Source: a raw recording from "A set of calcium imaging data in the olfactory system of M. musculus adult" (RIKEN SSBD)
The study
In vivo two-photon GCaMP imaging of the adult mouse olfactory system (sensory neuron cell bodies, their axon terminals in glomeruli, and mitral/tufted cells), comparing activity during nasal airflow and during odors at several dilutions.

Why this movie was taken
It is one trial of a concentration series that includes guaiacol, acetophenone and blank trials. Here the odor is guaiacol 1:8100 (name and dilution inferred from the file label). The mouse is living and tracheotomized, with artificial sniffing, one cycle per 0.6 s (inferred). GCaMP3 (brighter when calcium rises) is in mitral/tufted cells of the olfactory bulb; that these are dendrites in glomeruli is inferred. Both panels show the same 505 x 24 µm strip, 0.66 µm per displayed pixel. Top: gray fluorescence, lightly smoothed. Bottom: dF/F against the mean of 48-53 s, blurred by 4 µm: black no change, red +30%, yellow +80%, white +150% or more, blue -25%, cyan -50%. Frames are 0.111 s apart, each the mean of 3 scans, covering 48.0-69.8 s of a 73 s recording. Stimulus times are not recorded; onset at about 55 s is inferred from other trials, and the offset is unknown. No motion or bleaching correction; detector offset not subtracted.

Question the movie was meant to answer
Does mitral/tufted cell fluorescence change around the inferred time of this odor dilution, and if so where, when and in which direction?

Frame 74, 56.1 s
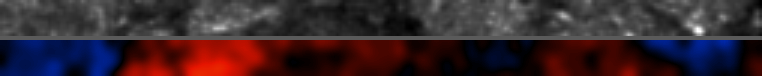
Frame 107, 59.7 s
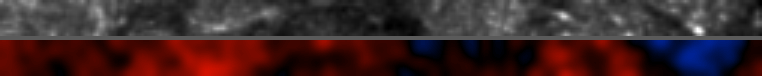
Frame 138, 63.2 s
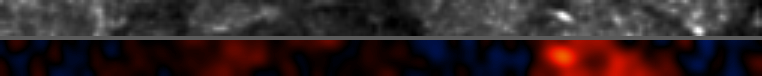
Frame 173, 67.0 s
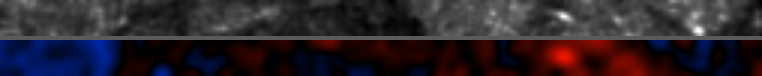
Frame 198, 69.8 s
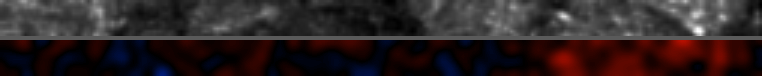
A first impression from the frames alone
One glomerulus shows a delayed, stepwise calcium surge 6-7 s after inferred odor onset. Seen: this tuft is only weakly raised from about 56-58 s. It then jumps at about 61.6-62.1 s to sniff peaks of 28-32%, with 54-56% in the compact structure (values from the notes). The kymograph shows separate bright pulses on a raised floor at about 62.1, 62.7, 63.3 and 63.9 s, then a taper over several seconds. No other territory surges. Known: GCaMP3 decay is far shorter than this taper, so the drive must be prolonged. Inference: the candidates are release from inhibition at odor offset, arrival of slow or residual odor, or facilitation crossing a threshold. The notes say this tuft is suppressed in the blank trial.

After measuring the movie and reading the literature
One smell module surges as the odor ends
In a single trial in one mouse, one odor-processing module in the brain's smell centre brightened slowly during a very dilute odor and then jumped within about one sniff, close to the moment when the odor appears to have ended; this fits an "odor-off" response better than a delayed response to odor onset, but no repeat or valve record exists to prove it.

What cannot be tested comes first: there is one guaiacol trial, no valve record, no varied odor duration and no sensory-terminal recording. The cause below is an inference from timing.

The surge itself is real, in 1 tuft of 1 trial. Sniff-averaged fluorescence climbs from about 5% at 56.7 s to 14% at 61.5 s, then reaches 25% in one cycle; its compact bright spot goes from 23 to 40%. The step, +11.6 per cycle, exceeds every step before 54 s or after 65 s in five movies (maximum 6.2), and 15 of 15 sub-blocks of the tuft exceed their own baseline maximum. Odd and even frames give it separately, and the gray panel agrees, so averaging, sniff aliasing or colour scaling did not make it. The first reader missed that a ramp precedes it. The bright pulses are the ordinary sniff rhythm, whose size barely changes; the floor rises.

Late onset response or odor-end response? Three of three acetophenone trials half-fall at 61.4-61.5 s, giving a clock for odor end; the guaiacol step is centred at 61.64 s. One independent territory, the left one, changes beyond noise in the guaiacol movie at that time, in mean and in sniff phase (25-26 deg, null maximum 13 and 9). The bright spot's delayed phase also returns to baseline. I put an OFF response at about 60%.

Several measurements speak against it. The tuft as a whole has no significant phase reset. The spot's phase is late again at 65.7 s. Changes in the bright territory and in B at the step are within noise; the blank's tuft, suppressed by about 5%, returns without overshooting its earlier range, and about a second later; only 1 of 3 acetophenone trials has a rebound bump beyond noise. A slower rise over the same pixels at 67-69 s in acetophenone 1:100, with no known stimulus and a similar map, shows that this tuft can rise on its own or long after odor. Residual guaiacol could explain the tail of 4-5 s, which GCaMP decay cannot, since the same pixels fall from 96 to 8.5% in 1.2 s in another trial.

OFF responses are known. The nearest paper opened, PMC3578271, found them in 2% of 91 responding glomerular regions and proved them by varying odor duration; mitral/tufted cells signal concentration decrements; facilitating and prolonged responses are known. The source paper was not found. What is left as new is one unreplicated mitral/tufted example of a ramp, an apparent OFF step and a sniff-phase return in its bright spot.

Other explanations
1. Residual or falling guaiacol concentration (slow desorption, passing an optimum, escape from antagonism): about 17%. For: tail of 4-5 s, late spot phase at 65.7 s. Against: A and B respond within about 1 s of 55 s, so delivery was not wholly slow. Untestable without vapour or terminal recordings. This also depends on odor end, so it overlaps with OFF.
2. Facilitation or threshold crossing locked to onset: about 10%. For: the ramp. Against: jump 11-15 points above the ramp's line and its coincidence with the acetophenone offset and A's change. Odor duration was not varied.
3. Spontaneous or state-driven rise: about 12%. For: acetophenone 1:100 shows a rise over the same pixels at 67-69 s with no known stimulus (E -3.6% at 66 s to 11.6% at 68 s, 1 s bins; map correlation 0.79 within the tuft and 0.85-0.87 over wider strips, higher than for the blank's release over those wider strips, 0.51-0.53). Over two cycles it reaches 8.6 (E) and 12.4 (spot) against 12.5 and 20.4 for guaiacol. Against: it is slower, 5.5 against 11.6 per cycle.
4. Motion, focus, colour scale or averaging: about 1%.

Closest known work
Nearest: PMC3578271 (passages opened), mouse juxtaglomerular neurons and glomerular regions: calcium OFF responses, proved by varying odor duration, in 3% of responding cells and 2% of 91 responding glomerular regions; inhibited cells may rebound. Same: a glomerular rise at odor end. Differs: not genetically limited to M/T cells, no artificial-sniff phase. What is left as new is small: one apparent M/T-tuft OFF step on a ramp, with a sniff-phase return in its bright spot.
PMC6397952 (passages opened): a subset of mouse M/T cells signals concentration decrements. Spikes, not glomerular calcium.
PMC8059884 (passages opened): facilitating rises and prolonged post-offset increases in glutamate onto M/T dendrites, correlated with M/T calcium. Matches the ramp and tail; no offset step in the passages read.
PMC3610170 (passages opened): apparent offset responses in awake mice may come from sniff bursts; here the rhythm stays at 0.6 s.
PMC8578712 (passages opened): facilitation and adaptation under artificial inhalation; no offset step in the passages read.
PMC5719977 (passages opened): nothing relevant found.

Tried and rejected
Withdrawn after the added test: simultaneous release of F and rise of B at the step (both within noise); overshoot of E in the blank (inside its pre-stimulus range). Phase reset of the whole tuft: within noise. Acetophenone bump: beyond noise in 1 of 3. Sniff-pulse growth: amplitude hardly changes. Lateral motion: no jump; left-side fits failed in acetophenone trials because the image changed, and are ignored. Odd/even frame split: step survives in both halves. Acetophenone 1:100 bump at x 275-350 is another territory. First script failed for a missing module.

